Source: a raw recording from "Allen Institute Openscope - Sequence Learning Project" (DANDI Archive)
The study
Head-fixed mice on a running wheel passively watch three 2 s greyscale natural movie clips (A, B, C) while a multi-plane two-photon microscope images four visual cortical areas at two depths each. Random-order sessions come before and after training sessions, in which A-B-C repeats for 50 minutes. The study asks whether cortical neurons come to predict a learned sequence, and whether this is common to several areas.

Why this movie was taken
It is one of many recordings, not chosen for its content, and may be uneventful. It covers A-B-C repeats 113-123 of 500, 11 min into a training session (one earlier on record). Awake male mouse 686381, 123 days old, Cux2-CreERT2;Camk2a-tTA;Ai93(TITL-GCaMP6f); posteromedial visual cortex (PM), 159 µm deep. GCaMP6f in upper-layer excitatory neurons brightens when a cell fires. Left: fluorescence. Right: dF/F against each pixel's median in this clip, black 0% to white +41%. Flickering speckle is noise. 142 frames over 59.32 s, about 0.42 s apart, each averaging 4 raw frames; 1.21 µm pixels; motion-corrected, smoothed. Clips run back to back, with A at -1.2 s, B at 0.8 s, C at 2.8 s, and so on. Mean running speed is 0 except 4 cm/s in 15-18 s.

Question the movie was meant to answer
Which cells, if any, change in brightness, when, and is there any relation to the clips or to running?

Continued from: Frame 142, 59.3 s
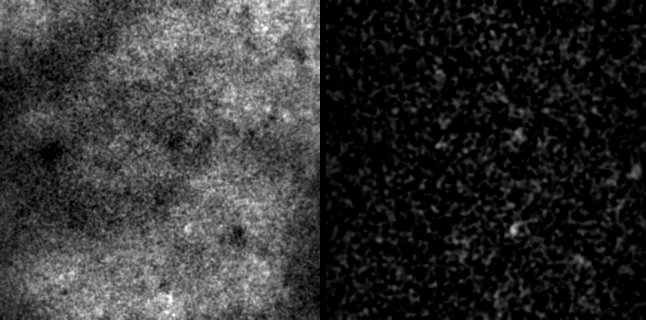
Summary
Layer 2/3 excitatory neurons in PM fire sparsely, probably because strong inhibition leaves few above threshold. Each burst fills the soma with calcium, which GCaMP6f reports for about a second or less, so the population shows brief turns among a few cells with near silence between. A central neuron fires around the opening of B, near or at the top of the scale in all ten Bs (for example 7.2, 25.2, 37.4, 49.2 and 55.1 s), with upper-right and right-margin cells and sometimes a lower soma (7.2, 25.2, 31.1 s). Lower-field and below-centre cells often follow later in B. A central pair with a right-margin cell marks A's onset in all ten later As, at very different strengths. Upper-field cells mark early C, and a left-margin neuron late C (16.4, 28.2, 40.4 s). Activity was broadest from 14.7 s through the only run. Neuropil rises after switches and falls late in clips, from shared input or perhaps screen light; the plane's fine structure barely changes, so depth shifts are unlikely.

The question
Partly answered. About forty small sites brighten, and several return at fixed clip phases: the central neuron at B (10 of 10), the A-onset group, the C-onset cells. Timing therefore relates to the clips, though strength varies. Running is not required, since most events occur at rest. About seven cells were active per frame in 15-18 s against one to four otherwise, but one bout cannot establish an effect, and elsewhere running lowers PM activity on average (PMC8967903). The movie does not show prediction: 0.4 s averaging and fixed order confound late A, early B and anticipation. In one minute of a random-order session two weeks later in the same field, the central neuron's site fired at five of eight B openings, following A, B, C or grey, and the lower-right cell that leads A here fired around the end of C when A did not follow. Image content is therefore enough for these cells, though it does not exclude an added effect of learning.

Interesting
1. Cells for A, B and C lie within about 30 µm: the central neuron fires at B, one 12 µm away at A and one about 19 µm away at C's opening. This fits the largely intermixed tuning of rodent V1, where clustering is weak (PMC4974656). Fairly confident; map every cell's clip tuning against distance, after excluding neuropil contamination.

2. The A-onset pair rise together in every A, and their peaks vary together over ten repeats (rank correlation 0.78), from faint (59.3 s) to saturating (53.0 s). They may share a drive whose gain changes between repeats, although where each frame falls in the transient, saturation and glow between neighbours also contribute. Moderately confident; test trial-by-trial correlations across all 500 repeats at full rate against pupil size, or stimulate one member optically.

3. The left-margin neuron's clear events fall in alternate Cs (16.4, 28.2, 40.4, weakly 52.6 s). Adaptation recovering over two sequences or a slow state rhythm could do this, but the same site fired in consecutive Cs in a later training session, so a fixed 12 s rhythm is unlikely. Low confidence; extract its full-rate trace across this session and vary the interval between Cs.

